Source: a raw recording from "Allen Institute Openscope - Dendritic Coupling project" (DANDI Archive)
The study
Awake, head-fixed mice, free to run on a wheel, watch Gabor-patch sequences and natural movies whose patterns are violated in later sessions. A two-photon mesoscope records two depths of a visual area at once, to compare apical dendrites with cell bodies below.

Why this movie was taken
It is one recording of many, not chosen for what it shows, with movies in their habitual forward direction. Female Rbp4-Cre;Camk2a-tTA;Ai93 mouse 698808, 107 days old, anteromedial visual area; GCaMP6f in layer 5 pyramidal neurons (brighter when calcium rises). Left: nominal depth 22 µm, aimed at apical dendrites. Right: 336 µm, aimed at cell bodies. Contrast is fixed but set separately per panel (gamma 0.7); a bright cell can ghost at the same spot in the other panel. Clip 0 to 50.11 s, 160 frames about 0.31 s apart, each averaging 3 raw frames (9.5 Hz), so faster changes are blurred. Motion-corrected and denoised by the authors; scale not recorded. Movies: 'worms' 0.8-9.8 s, 'flower' 10.8-19.8, 'Touch of Evil' 20.8-29.8, 'flower' 30.8-39.8, 'worms' 40.8-49.8, with 1 s blanks between. The mouse runs throughout (2.5 s means 6 to 47 cm/s; slowest at 32.5-35 s).

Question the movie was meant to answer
How does activity in the dendritic and cell-body planes vary during familiar movies, and are the two related?

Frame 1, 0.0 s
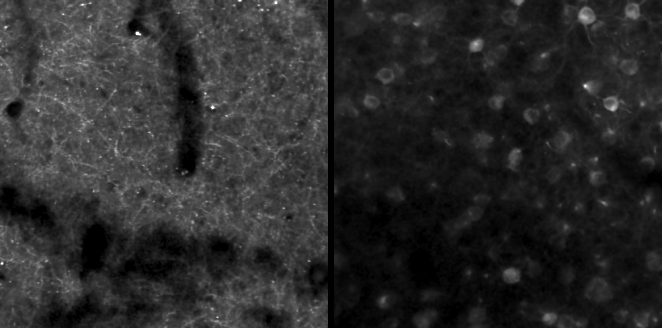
Layer 5 pyramidal neurons, the main output cells of this visual area, are being sampled at two levels. Their cell bodies collect input from nearby basal dendrites and fire spikes, while a long apical dendrite climbs to a tuft in layer 1, where feedback from other areas and neuromodulatory input arrive. In other work, back-propagating spikes and dendritic calcium spikes couple these compartments, though tuft branches can also act locally. GCaMP6f reports the resulting calcium, rising quickly with bursts and decaying over hundreds of milliseconds. The experiment asks how both levels vary as a running mouse watches familiar movies.

The first movie has not yet started. In the superficial plane, fine processes form a dense mesh, probably mostly tuft branches with some labelled axons, interrupted by unlabelled blood vessels. In the deep plane, many somata are dim rings because GCaMP6f is largely kept out of the nucleus. A few are brighter, including one with thin neurites, and a nearby cell tapers to an intense point, probably its apical trunk leaving the plane. One frame cannot separate recent firing from high expression. The dim lower region lies partly beneath the large vessel, so weaker fluorescence there need not mean quieter cells.

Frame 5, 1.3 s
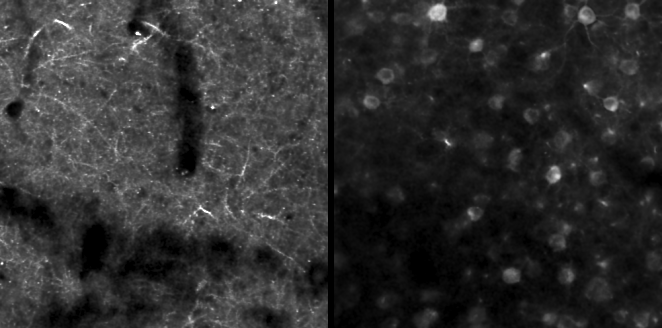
Shortly after "worms" begins at 0.8 s, a sparse group of layer 5 neurons becomes active in both planes. One mid-field soma is already rising at 0.9 s. By 1.3 s it is bright, as are a soma at the upper edge and a short process that is probably an apical trunk, while several dimmer somata rise too. GCaMP6f's rise suggests spike bursts, yet most neighbours barely change.

In the superficial plane, separate branches light up along much of their length at 1.3 s while the mesh around them stays steady. Extended segments suggest calcium invading tuft dendrites, from back-propagating or dendritic spikes, rather than single-synapse input. The near-coincidence fits shared drive or coupled compartments, but no branch can be traced to a soma here.

Movie onset is a plausible trigger, though one presentation cannot prove it. Before it, a few somata and one short superficial segment had already flashed, so there is ongoing activity, possibly related to running.

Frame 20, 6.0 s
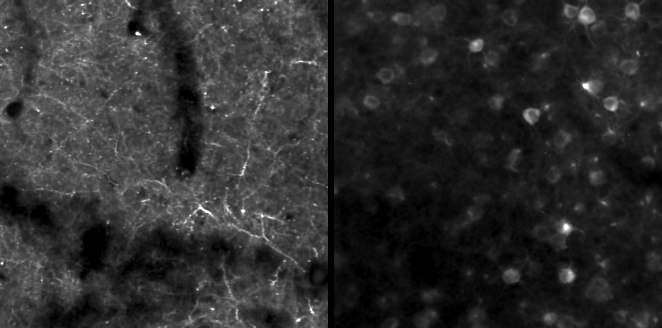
While "worms" plays on, activity passes between small groups of layer 5 neurons rather than staying with those active at onset. At 1.9 s one soma flares with its basal dendrites, suggesting a strong burst. It fades over roughly 2 s, slower than a single brief transient, so continued firing probably contributes. The round spot above it in the superficial plane is its ghost. Other somata peak at 2.5-2.8 s, both planes are quieter at 3.8 s, and a new set is active at 6.0 s.

Tuft branches change similarly, and one group repeats with the same soma. A forked branch just above the lower vessel, with neighbouring segments, rises at 1.3-1.6 s and again at 5.7-6.0 s, and a lower soma rises and falls with it both times. That repetition favours one coupled neuron, although no trunk is visible. At 4.7-5.0 s an upper-edge soma brightens with a branch beside the long vessel. The lower-edge branches lit at 4.1-5.0 s have no obvious soma, which could mean local dendritic events or somata outside the deep plane.

At 6.0 s the tapering cell brightens with its bright tip, supporting the apical-trunk reading. A tall process in the superficial plane, lying roughly above, lights along its upper part in the same sample, so this cell's tuft may be engaged too.

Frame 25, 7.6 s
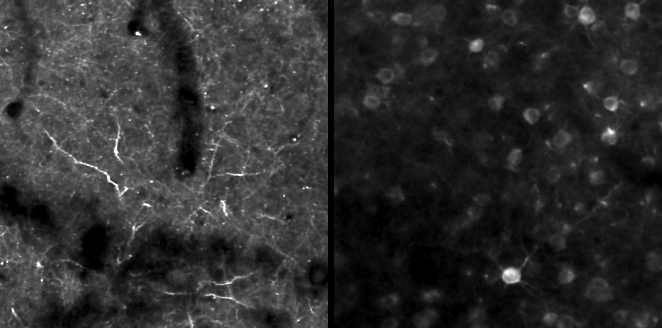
The active group of layer 5 neurons is replaced again while "worms" continues. The tapering cell and its trunk-like tip peak at 6.3 s and then fade together, and the tall process above follows the same course, dark again by 6.9 s. Soma, proximal trunk and this tuft branch therefore rise and fall within the same samples, as one cell would. An upper soma saturates and a mid-field soma brightens at 6.3-6.6 s as well. The branches near the lower vessel are already dim by 6.6 s, when a different branch beside the small vessel at the field's edge peaks; it is still bright at 6.9 s, while somatic activity is falling.

At 7.2 s another soma and its attached bright point, probably its trunk, light up. By 7.6 s a lower soma flares with its basal dendrites, probably a spike burst, while several separate tuft branches brighten within one 0.3 s sample. Such rapid engagement of long segments fits regenerative dendritic calcium spikes or back-propagating bursts. Some of these branches lie roughly above the flaring soma, making a shared cell possible, but the connecting trunk is unseen and synchronized neighbours would look alike.

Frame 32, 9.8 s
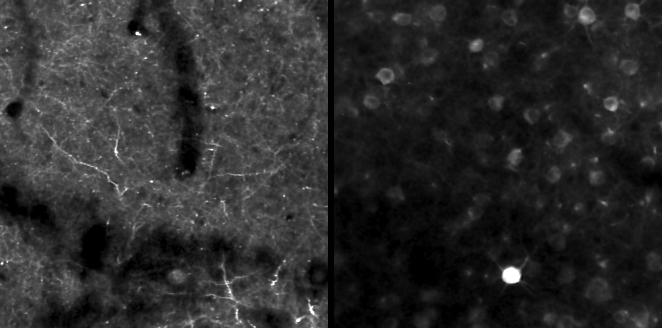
One layer 5 neuron now dominates the deep plane, and its repeated firing gives the best evidence so far of soma–tuft coupling. The lower soma that flared at 7.6 s reaches the display ceiling by 7.9 s and stays very bright through 9.8 s. Its basal dendrites are more informative: they peak at 7.9 s, fade by 8.8 s, brighten again at 9.1 s, then weaken. Probably two spike bursts account for this, with calcium clearing faster from thin dendrites than from the larger soma.

The separated tuft branches that lit at 7.6 s follow the same fade and return. This strengthens the shared-cell reading, although the connecting trunk remains unseen and common drive could still synchronize different neurons. A second branch group near the lower edge lights by 8.8 s, while the first is dim, and remains active at 9.5 s, so the tufts are not simply driven together.

Other somata take brief turns meanwhile, so sparse, shifting recruitment continues to the end of "worms".

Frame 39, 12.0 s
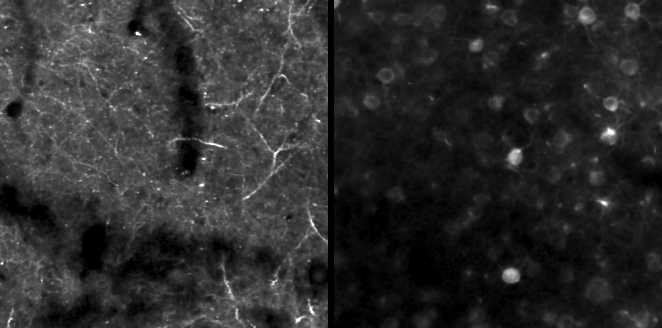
The previously dominant layer 5 neuron stops firing strongly during the blank: its soma dims steadily through 12.0 s and its basal dendrites fade, consistent with calcium clearance without a new large burst. The tuft branches that shared its earlier fade and return also stay weak, fitting the proposed link. The lower-edge branches fade too, but rebrighten at 12.0 s while this soma keeps dimming, so they probably follow another source.

During the blank, another soma and its attached bright point, probably its trunk, rise at 10.4–10.7 s, yet the superficial plane is quiet. Its output may not have invaded the tuft, or its tuft may lie outside the imaged plane.

"Flower" starts at 10.8 s with little immediate recruitment. At 12.0 s that pair flares again with a mid-field soma, a short process and many long tuft branches, within one sample. Shared excitatory drive triggering bursts and dendritic spikes is likely; a later movie feature or arousal could supply it.

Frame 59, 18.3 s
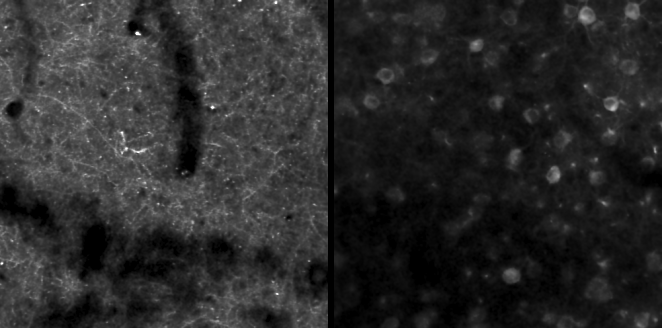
As "flower" continues, the broad recruitment peaks at 12.3 s and breaks up, and the tapering neuron then gives a second matched soma-tuft event. By 12.9 s most long tuft branches and the mid-field soma have dimmed. At 13.6-13.9 s the tapering cell and its tip flare while the tall process that lit with them at 6.3 s, now with side branches, brightens in the same samples and fades first. The repeat strengthens the shared-cell reading, though the trunk is unseen.

Other neurons match less well. The mid-field soma is bright again at 13.9 s and, about equally, at 16.1 s, but the long branches beside and across the vessel stay weak both times. The lower-edge branches return with it at 13.9-14.2 s yet are dark at 16.1 s. Either these branches belong to other neurons, or somatic firing engages the tuft only when bursts are strong or coincide with enough apical input.

At 15.1 s a lower-edge soma lights with tuft branches lying roughly above it, and the branches fade first, as faster dendritic calcium clearance would predict.

At 18.3 s a compact branch point lights in the otherwise quiet superficial plane; a soma well to one side had peaked 0.3 s earlier and is already fading. A local dendritic event is possible, but in V1 only 1.4% of tuft events lacked a somatic counterpart [PMC6974354], so a soma out of view is more likely.

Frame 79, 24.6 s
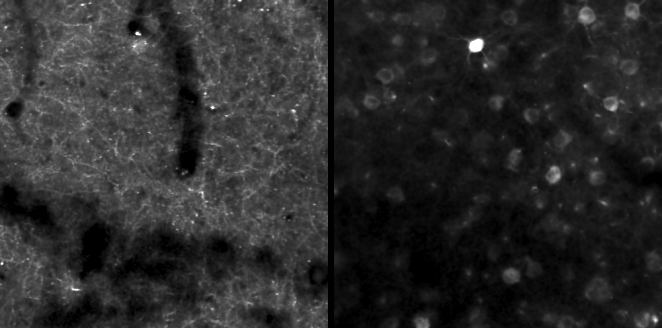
Layer 5 output stays sparse through the end of "flower", the blank and the start of "Touch of Evil". At 19.2 s two long tuft processes and other branches light while few somata are active. An isolated point in the deep plane brightens too; such points are probably trunks of neurons with deeper somata, so tuft events without a visible soma need not be local.

An upper soma then flares with its proximal dendrites by 20.5 s, during the blank, so "Touch of Evil" did not trigger it. The superficial plane is quiet, another burst without visible tuft engagement. At 21.4 s strings of small beads light there instead of smooth branches, suggesting boutons on labelled axons.

At 23.3 s scattered tuft branches light together, including small intense spots lying almost above a compact lower cell that brightens with them. The upper soma partly fades by 22.4 s, re-rises in this event and saturates at 23.6 s as calcium fills long basal dendrites, while a neighbour is also active; shared drive would explain the timing. By 24.6 s its dendrites dim before the soma; the superficial patch directly above is its ghost.

The mid-field soma active at 18.0 s is bright again at 24.6 s without the compact branch point, weakening any link between them.

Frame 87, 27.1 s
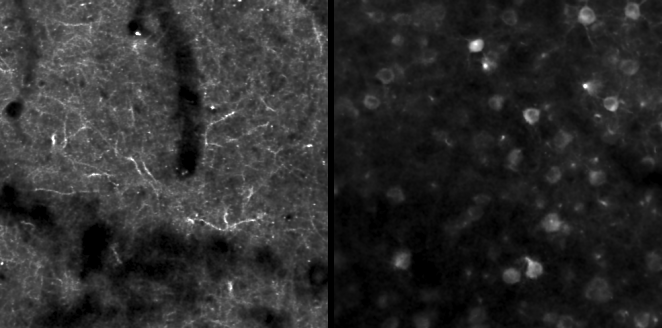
Layer 5 neurons pass from a lull into another broad recruitment, this time about 6 s into "Touch of Evil", so movie onset is not needed to evoke one. From 24.9 to 25.8 s the tufts are quiet and the upper soma dims as calcium clears. At 26.2 s one mid-field soma rises, with a long process above the lower vessel. By 26.8 s many separated branches are bright, along with two lower somata, and at 27.1 s the set shifts: the long process fades while paired branches, a forked branch and more somata strengthen. The staggering suggests shared drive, from a movie feature or arousal, tipping different neurons into bursts and dendritic spikes at slightly different times.

One lower soma brightens together with its tapering process, as the tapering cell does with its tip. The forked branch lies nearly above another newly active soma and is already faintly lit at 26.8 s, making a coupled pair plausible, though no trunk is visible. The bright point below the upper soma flares while that soma keeps dimming, so it probably belongs to another neuron.

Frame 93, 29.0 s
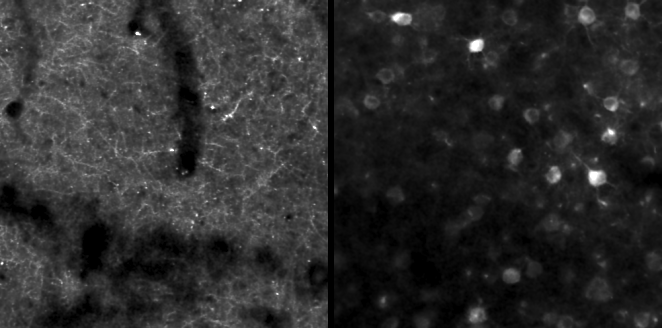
The broad recruitment breaks up quickly, and layer 5 neurons then burst with much less visible tuft activity. Most tuft branches fade by 27.4 s, including the forked one, yet the soma beneath it stays bright, even rising slightly, to 28.0 s. A soma that keeps rising is not explained by slow clearance alone, so it probably went on firing without engaging the tuft, or the branch belongs to another cell; that proposed pair remains uncertain.

One better-matched pair follows. A compact lower soma and a long tuft process with a forked end, roughly above and to one side, are both faint at 27.7 s, jump to full brightness in the same sample at 28.0 s and fade together by 28.7-29.0 s. A shared burst would do this, but the order is finer than the 0.3 s sampling and no trunk is visible, so back-propagation and a dendritic spike cannot be told apart.

Recruitment then shifts to other somata. An upper-edge soma flares from 28.4 s, a cell and its bright attached point at 28.7 s, and at 29.0 s another soma saturates within one sample as calcium fills its long dendrites. The upper soma also bursts again. The superficial plane shows only a short branch and a few points, so strong somatic output need not bring widespread tuft activation here.

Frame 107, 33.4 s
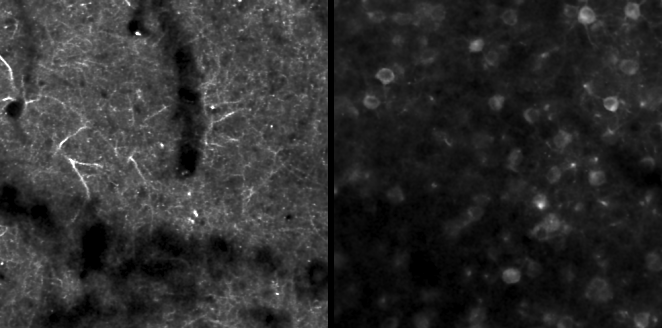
Layer 5 neurons wind down after their late burst, then the tufts engage strongly while few visible somata do. The saturated cell loses its dendritic signal by 29.6 s, before its soma clears, while the upper soma's neighbour flares briefly. During the blank at 30.6 s only a few tuft branches light, with modest somatic activity. "Flower" starts at 30.8 s, yet the tufts stay mostly quiet, with no repeat near 32 s of the broad event seen 1.2 s into its first showing. That weakens a fixed movie feature as that event's cause. One exception is informative: short paired branches that lit at 26.8 s light again at 31.8-32.5 s, and the same lower soma rises with them, so this may be another coupled neuron.

At 33.4 s, several long, branching tuft segments brighten together, suggesting dendritic calcium spikes or back-propagating bursts. Below, one ring-shaped soma is moderately bright, as are a few isolated points, probably trunks. A compact cell with an intense point lights again with the same small tuft spots nearly above it as at 23.3 s. Many of the other branches may belong to deeper or out-of-field neurons. The event falls within the mouse's slowest running, so faster running is not required for it, though a change in arousal could contribute.

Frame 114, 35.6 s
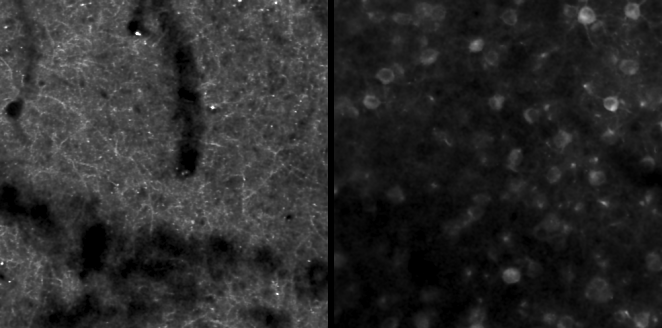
The tuft event peaks and collapses within about a second, and the deep plane supports a contribution from neurons whose somata lie deeper. At 33.7 s a spray of branches beside the long vessel joins those already lit, while an isolated deep point flashes and the compact cell with its intense point peaks. By 34.0 s the forked segments have faded, but a long process near the lower vessel brightens along with two further deep points, one roughly below it. Such step-by-step co-activation fits trunks carrying calcium between bursting somata and tufts, with different neurons engaged a fraction of a second apart, though no point can be traced to a branch.

Somatic activity follows with little tuft signal: by 34.7 s an upper soma is bright with thin dendrites, and a mid-field soma is up too. The dendrites fade by 35.0 s and the upper soma clears more slowly. By 35.6 s both planes are quiet although "flower" continues, so ongoing movie input alone does not sustain this activity.

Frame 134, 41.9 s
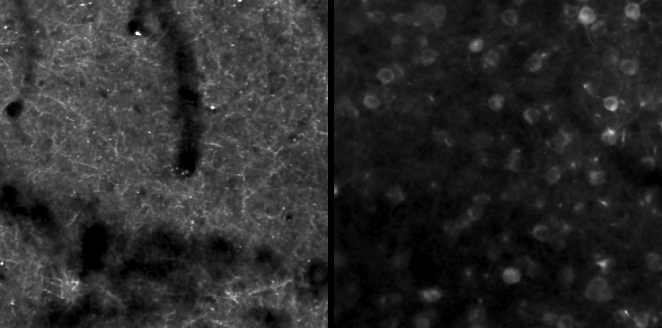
Layer 5 neurons go through a sparse stretch as "flower" ends and "worms" returns, with tuft-dominated and soma-dominated moments. At 36.2-36.6 s several separate tuft branches at the lower margins brighten, suggesting dendritic spikes or back-propagating bursts. In the deep plane only a few cells join, chiefly the cell with the attached bright point; the tapering cell stays dark.

By 38.4 s both planes are quiet. A mid-field soma that had risen weakly at 37.5 s and returned to baseline then flares at 39.1 s and fades within about a second, as one short burst would, with no visible tuft partner. An upper soma briefly saturates at 39.7 s.

The cell with the attached point starts to brighten in the sample that spans "worms" onset (40.7-40.8 s) and saturates by 41.0-41.3 s. Visual signals would hardly have had time to reach the area, so its firing may have begun in the blank; the tufts stay quiet. By 41.9 s it dims while two lower tuft groups light, and below each, roughly, a soma or bright process is active. One of these pairs also rose together at 7.2 s. Coupled pairs are plausible, though no trunk connects them, and somatic calcium often rises without any matching tuft signal.

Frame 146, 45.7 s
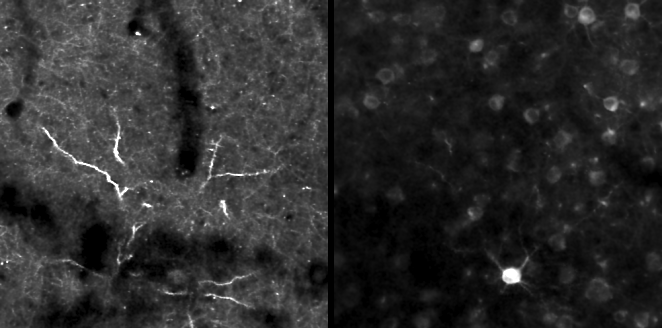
Layer 5 neurons move from broad recruitment to one cell's soma-dominated firing, then to this interval's most striking joint soma-tuft event. At 42.5 s, 1.7 s into "worms", several somata and scattered tuft branches light together. Among them are the forked branch above the lower vessel and the lower soma that rose with it earlier in the clip. At 43.2-43.5 s the upper-edge soma and the branch beside the long vessel co-activate again, as at 4.7-5.0 s. Such repeats argue for coupled neurons rather than chance overlap.

The cell with the attached bright point is then intense at 43.8-45.1 s, dipping and re-rising at 44.8 s, probably two bursts, while the tufts stay mostly quiet. Calcium near the soma again need not be matched in the imaged tuft.

By 45.7 s the lower soma dominant at 7.6-9.8 s saturates, and the same long basal dendrites fill. Tuft segments appear around and above it within the same 0.6 s in nearly the same pattern as at 7.9 s, suggesting a strong burst with a tuft-wide calcium spike. The branches' gaps fit one tree weaving through the plane, although no trunk is visible and initiation order is unresolved. The cell fires about 2 s earlier in "worms" than before, so strict locking to one movie feature seems unlikely.

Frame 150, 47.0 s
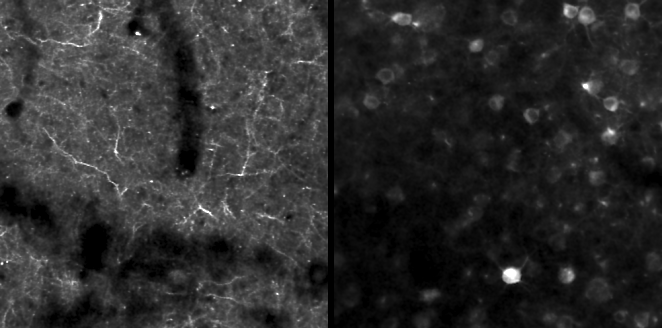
The single-neuron event ends as one unit, then several soma-tuft pairs seen earlier in the clip re-engage one after another. The long tuft segments hold through 46.0 s and then dim together by 46.3 s and onward, on both sides of the vessels, while the lower soma's dendrites fade too. This shared decline strengthens the one-tree reading. The soma stays saturated, so its decay cannot be compared, but faster calcium clearance from thin dendrites would explain the difference.

At 46.3-46.6 s the branch beside the long vessel and the upper-edge soma co-activate for a third time, the branch fading first. The forked segment above the lower vessel lights with the dominant cell's neighbour, its regular partner. At 47.0 s the tapering cell and its tip flare while the tall process lights with them, as at 6.3 and 13.6 s. Each partner keeps its own branches, which common drive alone would not readily produce, so these are probably coupled neurons with trunks out of the planes.

A long upper process also lights at 46.3-46.6 s, about 0.6 s before a soma roughly beneath it flares. The same process was bright at 19.2 s while that soma was silent, so the two probably belong to different cells and the order says nothing about tuft-first spiking.

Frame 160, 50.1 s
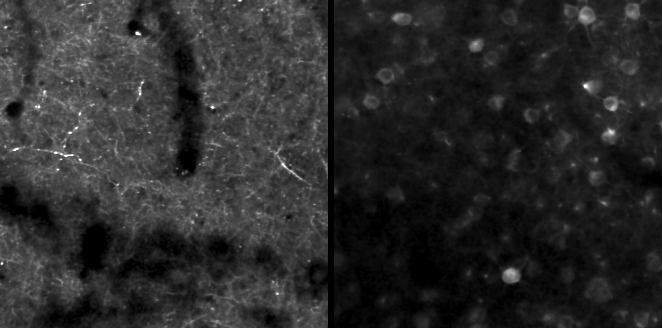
Layer 5 neurons return to soma-dominated firing as the tuft event fades, and at the end the superficial plane activates with little somatic partner. The tapering cell and tall process peak together at 47.3 s. So do a long process beside the vessel and an isolated deep point near its lower end, but that point also flashed at 34.0-34.4 s without this process, so a shared trunk is doubtful. By 48.5 s most tufts are quiet. The dominant lower soma re-brightens slightly at 47.6 s with no rise in its tree, probably a weaker burst, then falls below saturation by 48.5 s and clears, close to its starting level by 50.1 s.

An upper-edge soma is intense at 47.9 s and again at 49.2-49.5 s, probably two bursts, without a matching tuft event. The tapering cell rises again at 49.5 s to about 60% of its 47.3 s peak, and this time the tall process stays weak. Smaller transients failing to reach the tuft fit V1 layer 5, where small somatic events attenuate along the apical dendrite more often than large ones [PMC6974354].

At 49.5 s, before "worms" ends, strings of bright beads light up and strengthen through 50.1 s, on the same sites as at 21.4 s. Beads that recur in place suggest axonal boutons, though uneven dendritic calcium could look similar. A smoother forked process joins at 49.8-50.1 s.

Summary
Layer 5 pyramidal neurons combine basal input near the soma with apical input in the tuft; back-propagating and dendritic calcium spikes can link the two. Here GCaMP6f showed sparse, shifting activity, with small groups of somata and tuft branches lighting for about a second against largely steady neighbours. One lower neuron flared at 7.6 s and again at 45.4-45.7 s with the same spread of tuft branches, which faded and returned with its basal dendrites. Other pairs also repeated: a forked branch with a lower soma (1.6, 6.0, 42.5, 46.6 s), a branch beside the long vessel with an upper-edge soma (5.0, 43.5, 46.6 s), and a tall process with the tapering cell (6.3, 13.6, 47.3 s). Broad recruitments came at 12.0-12.3 and 26.8-27.1 s. Tufts engaged strongly at 33.4-34.0 s with few active somata, but both planes were quiet by 35.6 s as "flower" continued. A cell with an attached bright point was intense at 43.8-45.1 s with quiet tufts. At 49.5-50.1 s beaded superficial processes lit while somatic activity was limited to a few cells.

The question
Yes for relation, partly for cause. Activity in both planes is sparse and changes within seconds. The active areas of the two planes rise and fall together (r = 0.56; at most 0.39 when one is shifted in time), as they do in three other recordings (0.66 to 0.73), and particular somata repeatedly light with particular branches. The relation is incomplete: strong somata occur under quiet tufts (20.5, 29.0, 43.8-45.1 s), and tufts light with few active somata (19.2, 33.4 s), where isolated deep points suggest deeper parents. No trunk is traced between planes, and shared drive could contribute. Active tuft area in the blanks was about a third of that during movies, but only four 1 s blanks were sampled. Two showings each of "worms" and "flower", with running throughout, cannot separate movie drive from behavioural state.

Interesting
1. The lower soma bursts with the same tree-like tuft pattern in both "worms" showings and in no other movie, about 2 s earlier in the second. This could be a dendritic calcium spike tied to the movie but not to one feature. Whole-field patterns were no more alike between "worms" showings than between different movies, so selectivity is uncertain. Shared identity is likely; a z-stack tracing the trunk and many repeats would test both.

2. The tapering cell's tall process lights only with its larger transients (6.3, 13.6, 47.3 s), not with those about half as large (27.1, 49.5 s). Tuft engagement may depend on burst strength, as in V1, where about 40% of somatic transients fade before the tuft, mostly smaller ones [PMC6974354]. Five events give moderate confidence; faster imaging with spike recording would test it.

3. Beaded strings light at 21.4 s and, on the same sites, at 49.5-50.1 s. They could be boutons of labelled layer 5 axons, meaning the superficial plane partly reports axonal output. Confidence is moderate, because dendritic calcium can look uneven. High-resolution reconstruction or a presynaptic marker would test this.

